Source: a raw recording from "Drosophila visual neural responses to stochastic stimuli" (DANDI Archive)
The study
The authors image neurons of the motion-detection circuit in the optic lobe of living Drosophila by two-photon microscopy while flies view visual stimuli. They alter ion channel expression in single cell types to ask how input timing relates to the speed tuning of motion detection. T4 (light edges) and T5 (dark edges) are direction-selective; T4 receives excitation from Mi1 and Tm3 and inhibition from Mi4 and CT1.

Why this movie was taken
It is one of many recordings comparing manipulated flies with controls. By its label (T4T5_GC6f_Mi4), this female is a genetic control: Mi4 driver, no manipulation. T4 and T5 carry GCaMP6f, brighter as calcium rises. Left: fluorescence, fixed contrast. Right: dF/F against each pixel's 25th percentile in this clip, -39.2% (black) to +502.4% (white), dim pixels damped. The clip is the first 780 of 12762 raw frames, 4 averaged per frame (about 0.31 s), 0 to 59.69 s, assuming 13 Hz (the series header says 3 Hz, taken as an error). Stimulus content and times are not stored; scale and orientation are unknown. Averaging hides fast events. Frames appear already motion-corrected, so black margins and jumps can occur; bleaching is uncorrected. Horizontal stripes or uniform flicker are probably stray stimulus light. The clip was not chosen for content and may be uneventful.

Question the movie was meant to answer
Does calcium in the T4 and T5 neurons of a control fly change during the session, and if so where and when?

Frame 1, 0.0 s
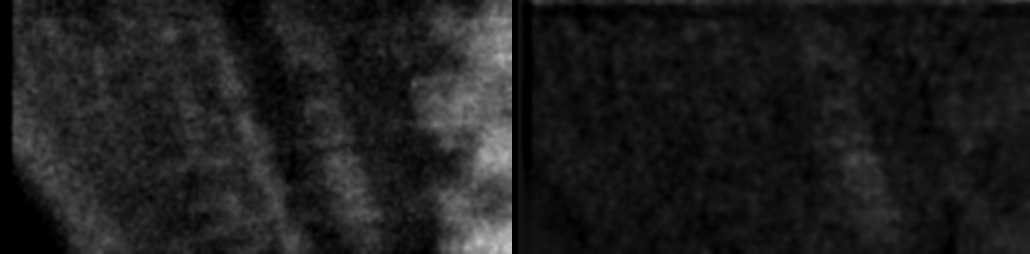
T4 and T5 are the first direction-selective neurons in the fly's motion pathway. From other work, T4 dendrites occupy the innermost medulla layer (M10) and T5 dendrites the first lobula layer (Lo1), while the cell bodies of both lie in the lobula plate cortex [PMC6797552]. Each cell compares inputs from neighbouring points in visual space, and its axon ends in one of four lobula plate layers, sorted by preferred direction; layers 1 and 2 prefer opposite directions, as do 3 and 4 [PMC5582866]. In T4, excitation from Mi1 and Tm3 meets inhibition from Mi4 and CT1, and the relative timing of these inputs is thought to shape speed tuning. This fly carries the Mi4 driver without a manipulation, so its responses should reflect the unaltered circuit. Motion that suits a group of cells should open calcium channels and brighten GCaMP6f in their processes.

The labelled processes form a broad, faint neuropil and a narrower band separated from it by a dark gap, with bright, lobed tissue beyond. These probably include lobula plate terminals, a dendritic layer and perhaps clustered cell bodies, but the orientation is unknown. Resting brightness there mixes expression level with calcium. Most of the population sits near baseline; only the narrow band shows dF/F modestly raised, in patches, suggesting that some of its processes already hold slightly more calcium, whether from a stimulus or ongoing activity.

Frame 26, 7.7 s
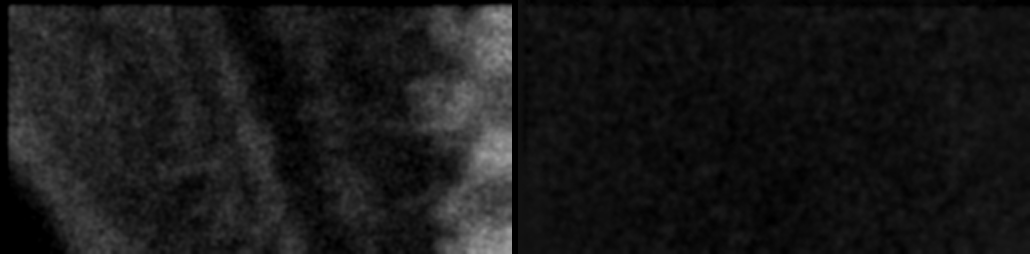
T4 and T5 pass through one brief, widespread round of activity and then return to rest. The narrow band is already raised at the start. Within 0.3 to 0.6 s GCaMP6f also brightens across the broad neuropil, in patches and along its edge facing the dark gap, while the narrow band is still raised and its quieter part rises too. By 1.2 s the narrow band has lost most of its signal; the broad neuropil fades more slowly, with a small focus near the far side and the outer border, farthest from the gap, lasting longest. Traces remain at 2.5 s, and from 3.7 to 7.7 s the population settles to baseline.

The rise is local and largely spares the bright lobed tissue, so stray light is unlikely to explain it, and bleaching cannot produce an increase. Because the two regions overlap in time, dendrites and terminals of the same cells could both contribute, though different T4/T5 groups driven together by the same motion would look alike here. The fall probably combines closing calcium channels with calcium clearance, leaving the cells quiet without suitable motion. Bleaching may add to the slower dimming.

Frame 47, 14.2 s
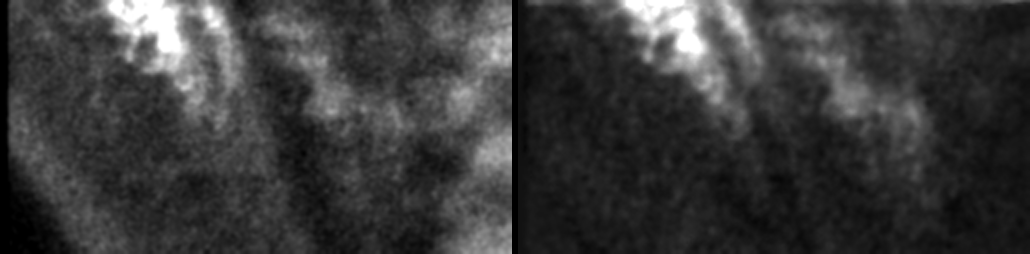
T4 and T5 go through two separate rounds of calcium entry, the second far stronger. From 8.3 s, processes along the broad neuropil's gap-facing edge and a patch deeper within it brighten modestly, peaking near 10 s. The edge fades by 11.1 s and the deeper patch lingers until about 12 s. A second round then enters from the opposite end of the field, and the region beyond the gap responds first: streaks rise there at 12.6 to 12.9 s, about 0.6 to 0.8 s before the broad neuropil lights up beside them at 13.5 to 13.8 s. By 14.2 s that end of the broad neuropil is intensely active, its brightest patches near the top of the dF/F scale, and activity on both sides of the gap extends further into the field.

The active neuropil forms two parallel strips, as expected if axon terminals in neighbouring lobula plate layers are active over the same part of visual space. The region beyond the gap may hold dendrites, but a lead of over half a second is too long for conduction within one cell, so its columns there probably view points the stimulus reached earlier. The tissue shifts too little to explain this rise. A slow, uniform brightening of the nearly unlabelled gap from 8 to about 11 s is probably stray light from a brightening screen, which would suit light edges and T4; it cannot produce local patches.

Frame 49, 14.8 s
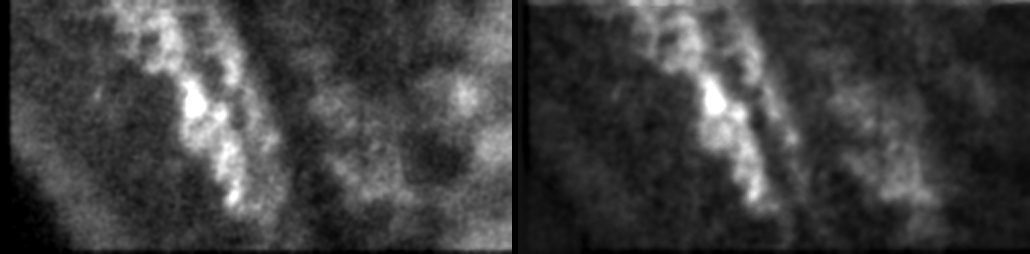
T4 and T5 activity now sweeps along the neuropil, recruiting new cells as earlier ones fade. Between 14.2 and 14.8 s, calcium in the first strip falls clearly where it was most intense, while the active front moves toward the opposite end in both strips. It advances through separate bright foci at 14.5 s, which may be individual terminals or small groups, and then becomes a nearly continuous strip. The region beyond the gap shifts the same way, its first-active part dimming sooner.

Neighbouring T4/T5 cells view neighbouring points in space, so this is probably an edge crossing the visual field and driving successive columns. Matching progression in separate neuropil regions favours this over activity spreading locally or tissue drift. The second, dimmer strip may be a layer preferring another direction, partly driven by this edge. Each site's fading trail probably reflects calcium clearance and GCaMP6f decay.

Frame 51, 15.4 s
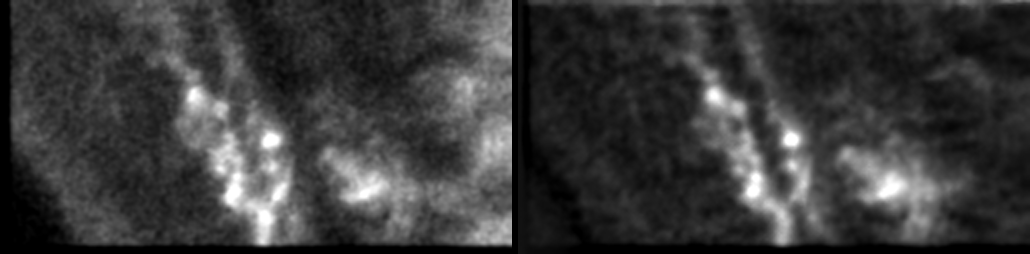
The wave of T4/T5 activity reaches the far end of the neuropil while the cells recruited first continue to recover. By 15.1 s, calcium in the first strip extends to the edge of the field, and by 15.4 s the early-active stretches of both strips are much dimmer. This continued orderly recruitment supports an edge passing over successive columns.

The second strip now lights up in a few compact foci that brighten from 14.8 to 15.4 s and rival those in the first strip. They are probably individual terminals or small clusters, so my description of this strip as simply dimmer no longer holds; some of its cells are strongly driven. Beyond the gap, the diffuse response condenses into an intense patch, still rising as much of the first strip fades, perhaps reflecting dendrites of the columns now being stimulated.

One early focus in the first strip outlasts its neighbours, possibly because it took in more calcium, clears it slowly or is still being driven.

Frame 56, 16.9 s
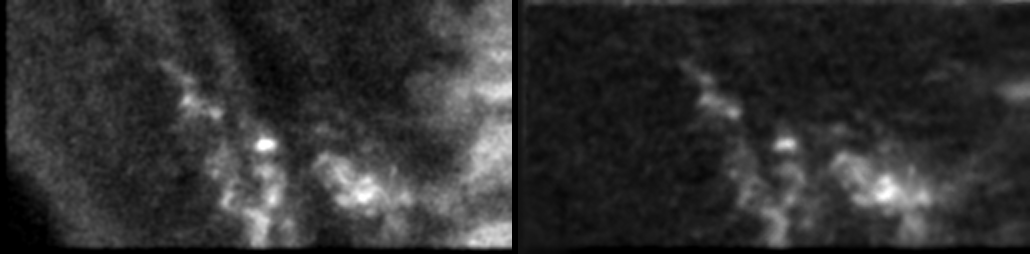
T4 and T5 are now mostly recovering: no new stretch of the two strips is recruited, and calcium falls steadily along both for about 1.5 s. This fits the edge having left the part of visual space these columns view, or having stopped, so that calcium clearance and GCaMP6f decay dominate.

Recovery does not simply follow the order of recruitment. The late-recruited stretches of the first strip lose about half their signal, yet an early focus there remains visible. In the second strip, one compact focus stays bright as its neighbours dim. These terminals may have taken in more calcium, clear it more slowly or still receive input.

The patch beyond the gap barely declines, unlike the strips. If it is dendritic, these processes may still be driven or may clear calcium slowly, but its persistence weakens my simple pairing of it with the same cells' terminals. Meanwhile one lobe of the tissue at the field's edge more than doubles its dF/F, to about 120%. Tissue shift does not account for it, because the signal stays when the tissue's movement is followed, and stray light would not pick out single lobes. If these are cell bodies, calcium is probably building up there slowly.

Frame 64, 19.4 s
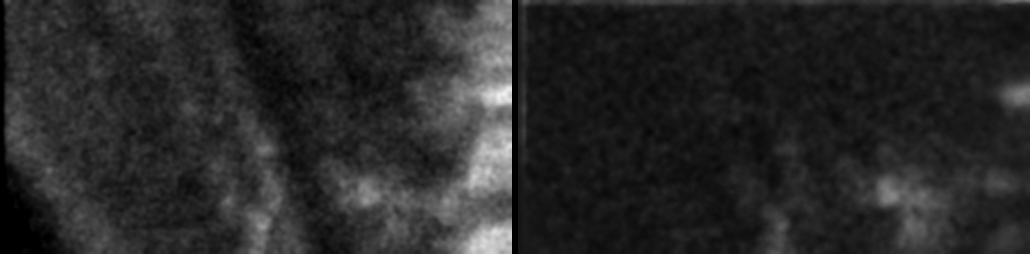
T4 and T5 complete most of their recovery, with calcium in both strips falling steadily to near baseline and no new stretch recruited. The foci that outlasted their neighbours fade too, becoming barely visible by 19.1 to 19.4 s. Recovery time depends on place: where this wave began, the strips fell to half within about 0.6 to 0.9 s of their peak, whereas the last-recruited end has needed about 1.5 to 3 s. Because the same cell types recovered quickly elsewhere, inherently slow calcium removal or indicator decay is an unlikely explanation. Input probably waned slowly at the far end, for instance if the edge slowed or stopped there, although a larger calcium load could contribute.

The region beyond the gap now clearly declines, but more slowly than the strips. Its first-active side empties first, leaving a raised core and an extension toward the lobed tissue, so these processes probably handle calcium differently or receive input longer.

The lobe at the field's edge reaches a plateau near 140% as the strips quieten, and a neighbouring lobe is raised less. Movement of the tissue does not explain this, so if these are cell bodies it is probably slow somatic calcium.

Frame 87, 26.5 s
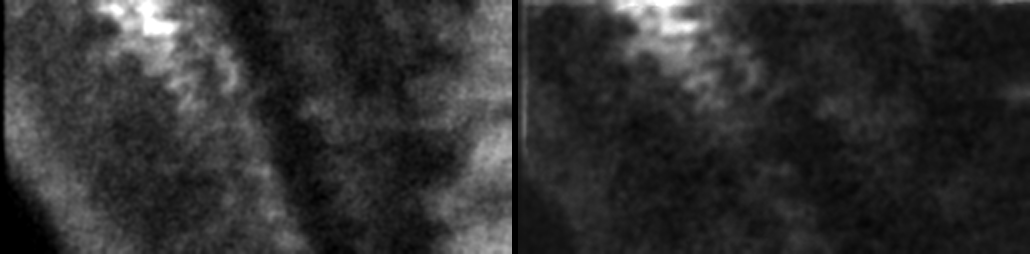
T4 and T5 all but finish recovering, respond weakly across the broad neuropil near 21 s, and then a new group takes up calcium strongly. By 20.6 s the strips are near baseline and the region beyond the gap holds about a fifth of its peak. Between 20.9 and 21.5 s, calcium rises together in an arch of fine processes, in a cluster at one end of the broad neuropil, and all along its outer border, farthest from the gap, which gains about 85% and may be another lobula plate layer. No front travels, and neither the lobed tissue nor the region beyond the gap joins in, so stray light is unlikely. The rise roughly halves by 23 s but lingers to 25.8 s, with a row of small foci in the gap-facing strip. Motion that poorly suits the strips, or suits another layer, could drive it.

Between 25.8 and 26.5 s, the end of the neuropil opposite that cluster brightens abruptly. Calcium is highest away from the gap and grades into smaller, patchy foci nearer to it, while most of the neuropil stays quiet. This restricted rise suggests motion over a limited part of visual space, strongly driving one group of terminals and neighbours more weakly. Whether another wave is starting cannot yet be judged. The response beyond the gap is faint, so the two regions are not recruited equally.

The lobe at the field's edge declines steadily to about a third of its plateau, far more slowly than any terminal, as expected of calcium in a cell body.

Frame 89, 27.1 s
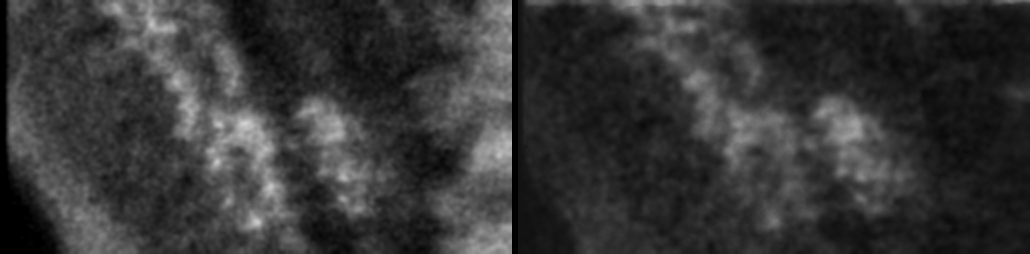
A second wave of activity is now sweeping through T4 and T5, answering the question left open at 26.5 s. Within about 0.6 s, calcium drops sharply in the terminals recruited first, while the active front runs along both strips of the broad neuropil. By 27.1 s it reaches a lattice of patches and small foci near the gap-facing edge. Silencing behind an advancing front again suggests an edge crossing successive columns, with calcium clearance dominating once it has passed.

Beyond the gap, processes light up in one patch by 26.8 s, then brighten and spread the same way as the front. This region therefore joined later rather than being largely spared, as my last note implied. Its matched progression fits dendrites mapping the same visual space.

Newly recruited terminals reach lower dF/F than those that started this wave. They may be driven less well by the edge's direction or contrast, although brighter resting fluorescence near the gap would also reduce dF/F.

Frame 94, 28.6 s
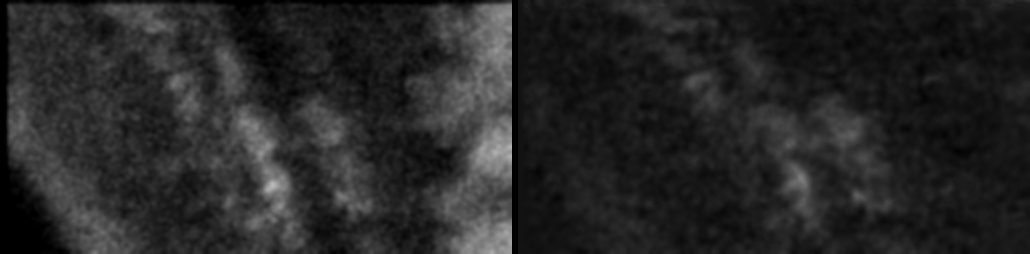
The second wave reaches its last T4/T5 columns, then gives way to recovery. From 27.1 to 27.7 s, a few compact foci at the far end of the gap-facing strip still take up calcium while the other strip and the earlier-active stretches dim, so the edge probably drives these last terminals before leaving their field of view. One of the two brightest foci starts fading after 27.4 s and the other after 27.7 s, and by 28.6 s both are much dimmer.

The gap-facing strip outlasts its neighbour, as expected if terminals in two layers receive different drive from one edge direction, though slower calcium clearance could do the same. Compact foci also appeared late in the first wave, suggesting that single terminals or small clusters respond unevenly.

Beyond the gap, calcium falls steadily, leaving a diffuse residue and a small focus at the far end. Here it declines roughly alongside the gap-facing strip, which weakens my earlier suggestion that this region inherently clears calcium more slowly.

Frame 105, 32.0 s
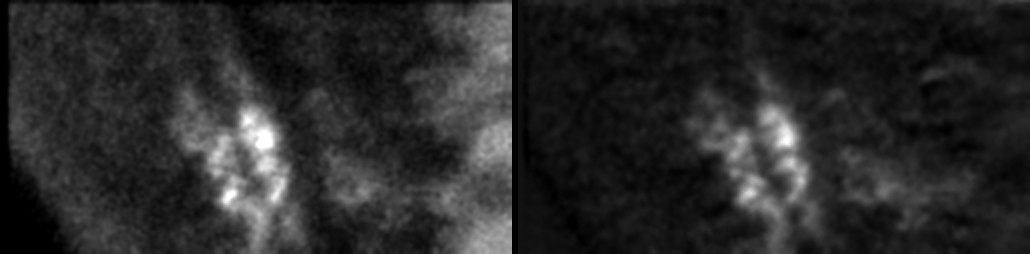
T4 and T5 finish recovering from the second wave, rest briefly, then take up calcium abruptly in a different pattern. The last raised terminals in the gap-facing strip and the processes beyond the gap fade together, reaching baseline by 30.8 s, again giving little sign that calcium clears more slowly beyond the gap. The cells are still near rest at 31.4 s. At 31.7 s, matching stretches of both strips and a patch beyond the gap switch on together. By 32.0 s the strips are intensely active, forming separate bright foci around a quiet core between the two probable layers.

This group overlaps the terminals the second wave reached last, so the stimulus probably now enters that part of visual space. Between these two frames calcium rises most in the next stretches inward, about fourfold or more, so activity is already spreading away from where it began. The gap-facing strip now has some of the highest dF/F, so its weaker second-wave response was probably weaker drive, not a limit set by resting brightness.

Processes beyond the gap rise only modestly. Slight tissue shift accompanies the onset but cannot produce so strong and local a rise.

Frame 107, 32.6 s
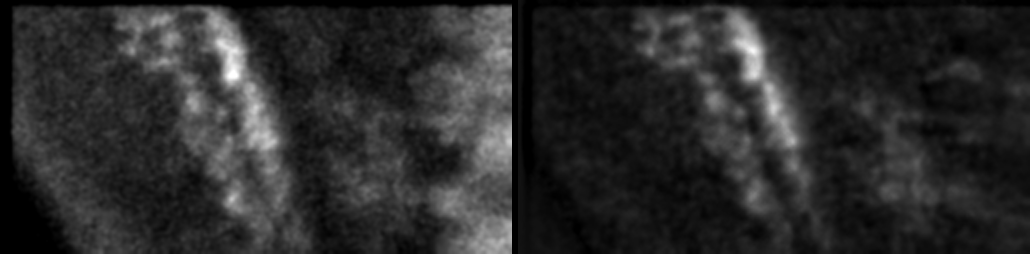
A third wave is now sweeping through T4 and T5, confirming the spread that began by 32.0 s. The active front runs along both strips together. By 32.3 s it lights up weakly active terminals ahead of the first foci, and by 32.6 s, about 1 s after onset, it reaches the field's edge while calcium falls in the stretches recruited first. Slight tissue shift cannot explain this handover. The wave starts where the first two ended and runs back along the strips, so the edge probably now travels in the opposite direction along this axis.

The gap-facing strip forms a strong, nearly continuous front, whereas its neighbour breaks into a dimmer lattice of foci, one of which lingers behind. In both earlier waves the neighbouring strip had started as the stronger one. If the strips are adjacent lobula plate layers with opposite preferred directions, as layers 1 and 2 or 3 and 4 are known to be [PMC5582866], this reversal of strength is what a reversed edge should produce, though uneven labelling or sampling could contribute.

Beyond the gap, the response stays weak but becomes more diffuse and extends the same way, as expected for dendrites mapping the same visual space.

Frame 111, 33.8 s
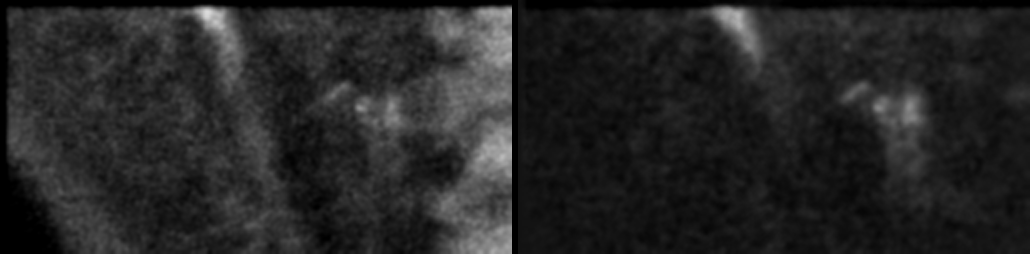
The third wave reaches the last T4/T5 terminals in view and gives way to recovery, while processes beyond the gap become more active. In the gap-facing strip, terminals at the field's edge reach very high dF/F by 32.9 to 33.2 s. The active stretch then shortens toward that edge and dims by 33.8 s, as expected if the stimulus has moved on and calcium clearance follows in recruitment order. The neighbouring strip's lattice peaks briefly at 32.9 s, falls to about a third by 33.5 s and is near rest by 33.8 s, supporting stronger drive to the gap-facing layer, although slower clearance there could contribute.

Beyond the gap, the diffuse response condenses into a few foci and a short, thin process, still bright at 33.8 s, while its earlier-active part dims and the side toward the field's edge is still rising. It is thus no longer weak, as I described at 32.6 s. Dendrites should not lag their own terminals by this long, so these processes probably belong to later-stimulated columns whose terminals lie outside the imaged area or plane.

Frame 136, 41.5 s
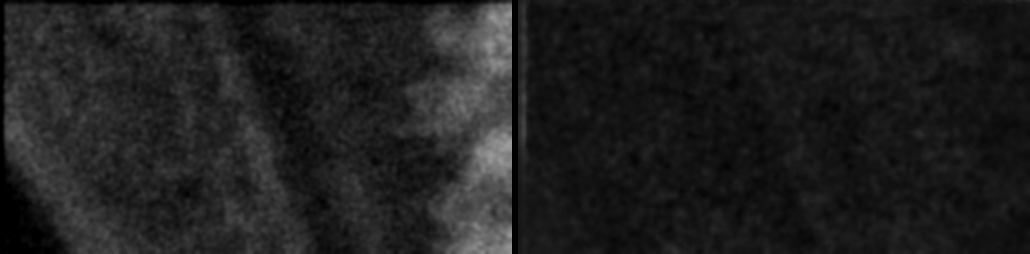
T4 and T5 finish the third wave, then a different set of processes takes up calcium more weakly and slowly before the whole population falls quiet. By 35.1 s the terminals at the field's edge have recovered, and only a trace remains beyond the gap. Meanwhile a faint band rises obliquely across the interior of the broad neuropil, already visible along much of its length. By 36.3 s it has separate foci; by 37.5 s one has become compact, and activity is strongest and broadest at the end opposite the third wave's finish. Nearly all of it is gone by 39.1 s.

This is less clearly a travelling front than the earlier waves, because early foci persist while the far end builds. Slow or poorly matched motion probably drives another lobula plate layer weakly, though spontaneous activity is possible. The region beyond the gap shows no matching new response, so its dendrites may be only weakly driven or the active cells' dendrites may lie outside this plane. From 40.3 to 41.5 s, the cells rest near baseline.

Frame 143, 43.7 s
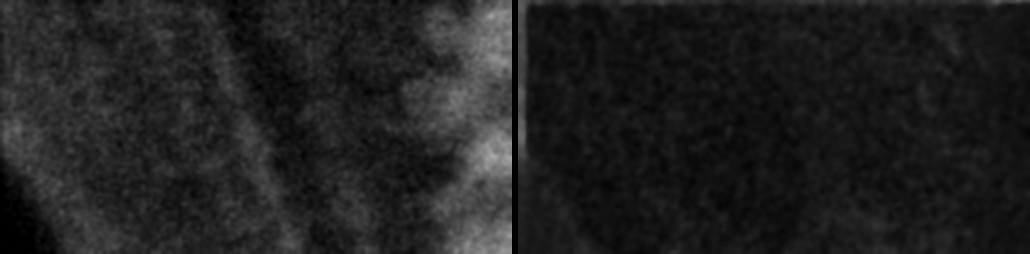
T4 and T5 stay at rest throughout these 2 s. No stretch of either strip, nor the oblique band that was last active, takes up calcium above the frame-to-frame flicker. Beyond the gap, a barely raised area at 43.7 s is too faint and too brief to count as a response. The thin rims of raised dF/F at the field's margin and along the lobed tissue come and go with small shifts of the tissue, so they do not report calcium.

Together with the preceding rest, this makes more than 3 s of quiet, so the weak oblique response left no lingering activity. The cells probably lack suitable motion in the part of visual space they view, either because the stimulus is paused or because it is elsewhere. T4 and T5 are known to need well-timed excitation to depolarise strongly, and this silence between waves fits that, although weak or subthreshold input could go undetected by GCaMP6f.

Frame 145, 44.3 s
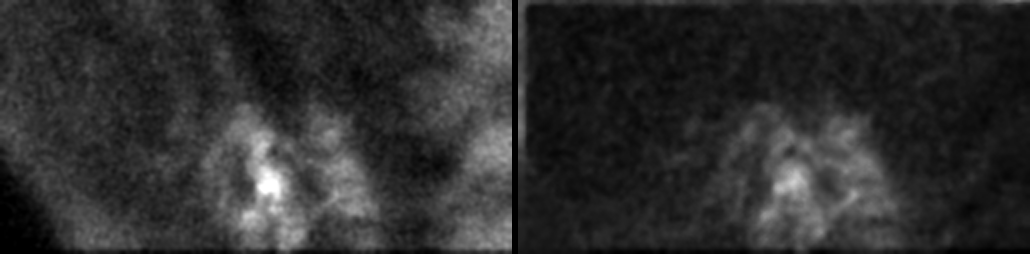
T4 and T5 leave their rest abruptly and take up calcium on both sides of the gap together. By 44.0 s, one end of the gap-facing strip has compact bright foci, and processes directly across the gap are also active. By 44.3 s the strip's main focus strengthens and both active areas extend further into the field. A fainter set of processes also appears deeper in the broad neuropil, while some foci near the field's edge dim slightly. This probably marks an edge entering this part of visual space, but two frames show only the start of a possible wave.

The near-simultaneous onset fits dendrites and terminals mapping the same columns. Fine active processes partly bridge the gap and could be connecting neurites, though blur may contribute.

The faint rise beyond the gap at 43.7 s, which I dismissed, lies close to where this response developed, so it may have been its earliest sign.

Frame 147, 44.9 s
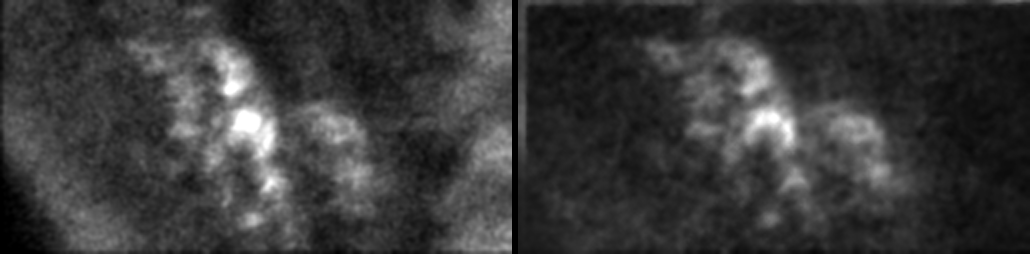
A fourth wave is now travelling through T4 and T5, confirming the start suspected at 44.3 s. In the gap-facing strip, calcium moves away from the field's edge: an arch of bright terminals forms around a quiet core by 44.6 s, and a new cluster lights up ahead of it by 44.9 s. The first main focus fades behind, but the arch remains bright. The deeper strip advances alongside through dimmer foci, one of which flares and weakens within about 0.3 s. This again fits an edge crossing successive columns in the same direction as the third wave, with stronger drive to the gap-facing layer.

Beyond the gap, activity keeps pace with the strip through its first stretches, and the processes nearest the field's edge dim slightly. By 44.9 s, however, its leading side has advanced only weakly past the point reached at 44.6 s, while the strip's front runs on ahead. If this is a dendritic layer, its map of visual space may be more compressed or tilted within this plane, so processes directly across the gap need not belong to the same columns, as I suggested at 44.3 s.

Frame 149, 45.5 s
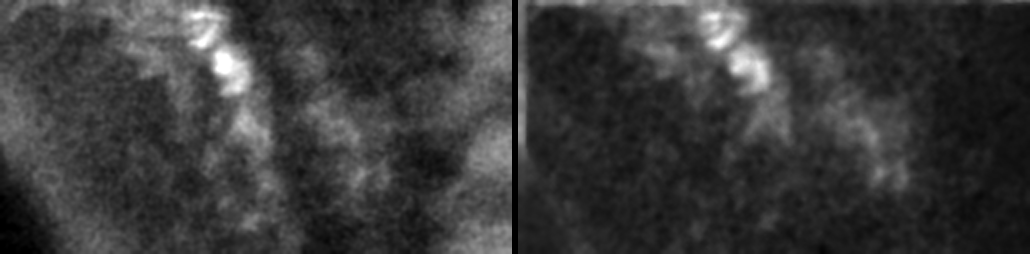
The fourth wave runs on through T4 and T5 to the far end of the gap-facing strip, having covered its visible length in about 1.2 s, much as the earlier waves did. The cluster that led at 44.9 s flares at 45.2 s as the arch behind it fades, and terminals at the field's edge light up ahead and stay bright at 45.5 s. This quick handover supports an edge crossing successive columns, with calcium clearance behind it. The deeper strip advances alongside: its middle dims while the stretch nearest the field's edge brightens at 45.2 s and holds at 45.5 s, but it reaches only about half the dF/F of the gap-facing strip, again suggesting weaker drive in that probable layer.

Bright terminals again curve around quiet cores, which might be thick unlabelled branches of their target neurons, the lobula plate tangential cells.

Beyond the gap, the older response dims slowly, but a faint patch appears farther along at 45.2 s and persists. This region therefore still follows the wave, weakly and behind the strip, as expected if the two maps are offset in this plane.

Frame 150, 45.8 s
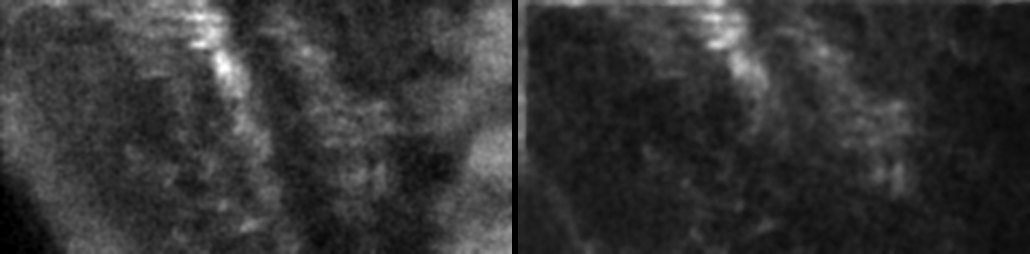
The fourth wave passes its peak in the terminals while T4/T5 processes beyond the gap continue to take up calcium farther along. In about 0.3 s, the cluster that flared at 45.2 s loses much of its signal and the forked trail behind it nearly vanishes. The last-recruited terminals, at the field's edge, dim less and are now the brightest. This graded fall follows recruitment order, as expected if the edge has passed and calcium clearance and GCaMP6f decay are taking over.

Beyond the gap, the faint patch seen at 45.2 s becomes part of a thin band reaching toward the field's edge, with a small new focus, while the older response there stays raised. This strengthens the view that this region follows the wave with a lag, consistent with an offset map. A faint rim along the opposite tissue margin and streaked outlines suggest slight movement, so the exact shape of this band, and faint specks deeper in the broad neuropil, are uncertain.

